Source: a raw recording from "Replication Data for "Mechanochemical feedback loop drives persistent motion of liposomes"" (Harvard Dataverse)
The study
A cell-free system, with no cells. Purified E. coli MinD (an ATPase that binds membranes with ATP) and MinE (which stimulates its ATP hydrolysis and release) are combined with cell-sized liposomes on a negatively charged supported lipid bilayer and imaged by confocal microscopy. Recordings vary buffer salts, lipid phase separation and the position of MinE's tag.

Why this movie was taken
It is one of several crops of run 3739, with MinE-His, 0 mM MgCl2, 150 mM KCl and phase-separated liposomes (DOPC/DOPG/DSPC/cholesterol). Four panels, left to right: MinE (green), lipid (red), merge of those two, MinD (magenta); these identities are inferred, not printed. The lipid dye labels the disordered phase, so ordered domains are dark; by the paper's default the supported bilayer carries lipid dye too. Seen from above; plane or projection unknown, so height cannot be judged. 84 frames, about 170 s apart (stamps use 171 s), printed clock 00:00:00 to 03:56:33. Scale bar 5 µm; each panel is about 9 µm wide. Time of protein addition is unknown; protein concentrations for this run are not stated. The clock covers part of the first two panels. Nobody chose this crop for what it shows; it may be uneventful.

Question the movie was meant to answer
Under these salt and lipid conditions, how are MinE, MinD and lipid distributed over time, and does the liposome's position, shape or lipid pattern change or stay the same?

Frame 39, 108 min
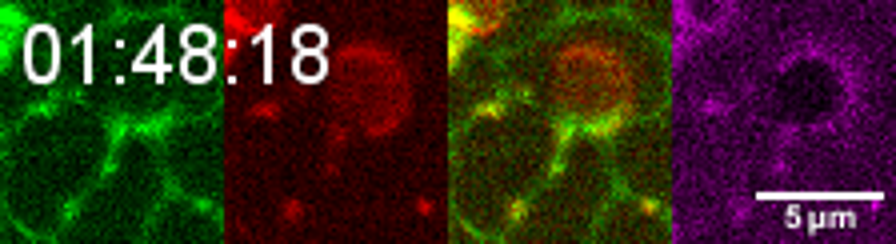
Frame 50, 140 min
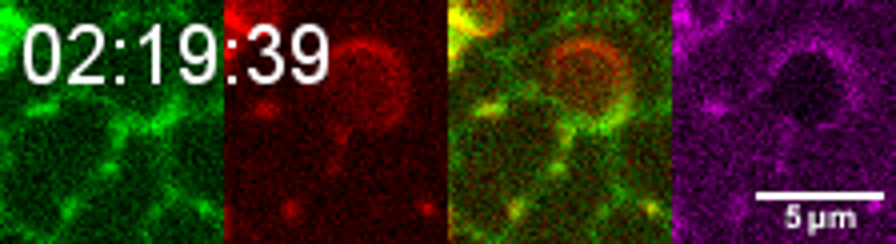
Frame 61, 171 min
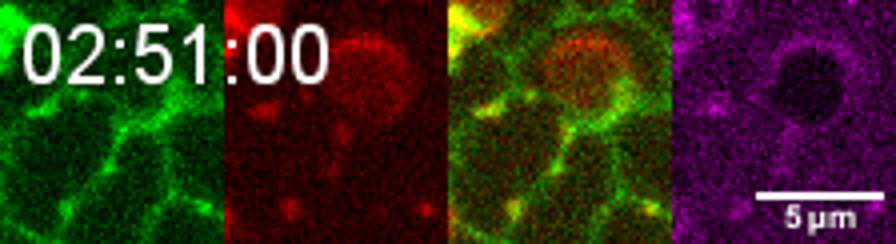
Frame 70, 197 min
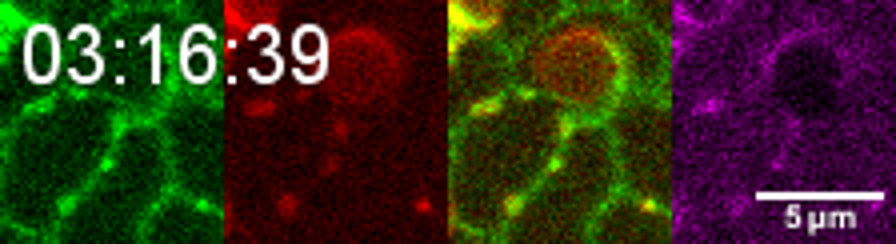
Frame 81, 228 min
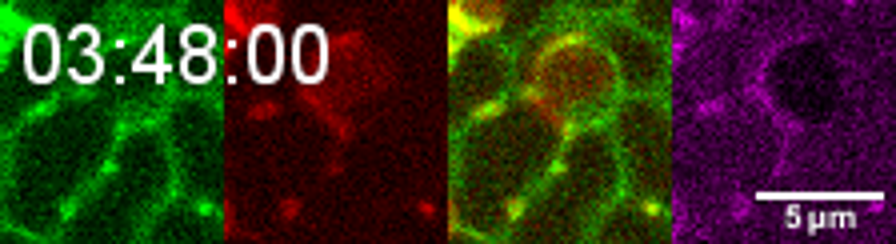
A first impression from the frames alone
Disordered lipid with MinD turns one way around a nearly parked liposome, MinE follows behind, and the turning speeds up. Frames: the disordered-lipid arc and the faint MinD rim turn together in one sense from about frame 39, while MinE advances along the flank they vacate. The turning is fastest after frame 70, although the MinD-poor footprint barely moves. Established knowledge: in travelling Min waves MinE is enriched toward the rear of the MinD zone, and this rim shows the same order. Inference: this may be a very slow circulating Min pattern coupled to the lipid domain, a liposome rolled or swivelled by its contacts, or a domain diffusing passively with proteins following. Acceleration late in the recording is unexpected if the system were simply running down.

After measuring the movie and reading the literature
Lipid cap turns on one slowing liposome
On one slowing artificial vesicle, a cap of fluid lipid and MinD protein turned one way around the rim for about two hours, and MinE brightened in each part of the cap's rear flank before the lipid left it; what caused the turn was not tested.

Untested first: this is one liposome, without height data and without protein-free or ATP-free controls, so the cause of the turning is not shown.

The liposome first travels up and right, away from a MinE-bright bilayer strand, with MinD and disordered lipid forward and MinE at the rear. After about frame 39 its MinD-poor footprint moves little (0.37, 0.16 and 0.14 um in three intervals), although the fitted lipid disc, biased by the bright rim, still shifts about 0.5 um in each.

The turning is real. Between frames 39 and 84 the lipid arc goes counterclockwise from about 50 to 160 degrees and MinD from about 40 to 168, for nine of nine centre choices; with the midpoint centre 15 of 15 smoothed lipid steps are positive. The strand stays near 240-250 degrees, so the image did not rotate.

Two parts of the first reading change. First, MinE rises before lipid falls in 6 of 6 sectors, by about 50 min early and 15-25 min later. It does not fill an already vacated flank. MinD is less tidy: its fall lies between in 4 of 6 sectors by medians, one ambiguous, comes after lipid at -45 degrees, and precedes MinE at 105. MinE lengthens from the strand rather than rotating, and finally overlaps the cap. Second, the acceleration is not pure turning. Before frame 70 both lipid edges advance about 50 degrees per hour at a width near 210 degrees; then the tail runs at about 210 degrees per hour and the front stops near the strand, so the arc shortens to about 145-150. MinD does not simply accelerate: 64-69, 32-38, then 82-96 degrees per hour.

It is not general. Of five other movies, one (3739-5) turns one way for about 40 min, with an attached satellite co-turning, but while travelling and later reversing by eye. 3739-2 goes both ways, 3739-4 does not turn, and two 100 mM KCl movies show no lasting arc. The MinE-lipid order was measured only here.

Projection matters. The plane is unknown and the file is an enlarged rendering with fixed display contrast. MinE near the bilayer and lipid on the wall may lie at different heights, which could create part of the lag; a height change could add to the late arc shortening. Neither easily gives 110 degrees of one-way turning.

I favour re-aiming of the travel polarity as a MinE-rich zone lengthens along one flank (45%), with tilting or rolling on the tether close behind (35%). The nearest paper opened, PMC7986748, shows MinDE working on vesicles over a bilayer; the passages read do not describe a turning lipid cap. The source paper could not be opened, and its title suggests the polarity itself is already its subject.

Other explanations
1. The whole liposome tilts or swivels on its tether/mesh and proteins follow, about 35%. For: both lipid edges co-move ~50 deg/h at constant width before f70; in 3739-5 gap and satellite turn together; disc-to-footprint offset turns from about 24 to 120 deg (rim-biased). Against: MinE arrives 15-50 min before lipid leaves; MinE arc lengthens while anchored; the tail outruns the front after f70. Not separable here without z-data.
2. Passive wandering of the lipid domain, about 10%. For: 3739-2 goes both ways, and one event can look one-way by chance. Against: 15 of 15 positive smoothed steps, in order with MinE.
3. Freely circulating Min wave, about 5%. Against: less than half a turn, anchored MinE, no repeat, late MinE/lipid overlap.
4. Artefact, about 5%. Drift and tracking do not explain it: strand fixed, nine centres agree. But the plane is unknown: a height change could exaggerate the late arc shortening, and the MinE-lipid lag could in part be two heights seen in one image.

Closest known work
Nearest opened: PMC7986748 (passages read). MinDE outside flat vesicles on a supported bilayer drive spreading, tubules and buds, also with Mg2+ removed and KCl lowered; it cites MinE accumulating at the rear of MinD zones. Same: Min proteins working on membranes over a bilayer, MinE behind MinD. Differs, and left as possibly new: turning of a lipid-domain cap on a liposome with MinE brightening before lipid loss.
PMC6823393 (passages read): Min proteins inside liposomes circle, and circling can change direction. Same: Min pattern going round a liposome. Differs: inside, repeated cycles, no lipid cap in the passages read.
PMC12931262 (not opened; abstract opening only): vesicles of controlled phase behaviour driven by an internal magnetic particle.
The source paper (not openable) is probably closest.

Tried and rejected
Disc fit by two-class separation hit its radius bound, dropped. A lipid-edge fit was biased toward the bright rim, so angles were tested over hole, disc, midpoint and six jittered centres. Single-threshold arc edges failed on the two-lobed early arc; replaced by sector timing. The -75 deg sector was left out of the order test because MinE was already high there. In 3739-5 the tracker locked onto the satellite; the refit is usable only to about f36. Rejected: that the whole acceleration is rotation (the arc shortens), and that MinE arrives only after lipid leaves. A strict MinE, MinD, lipid sequence was not upheld in all sectors.

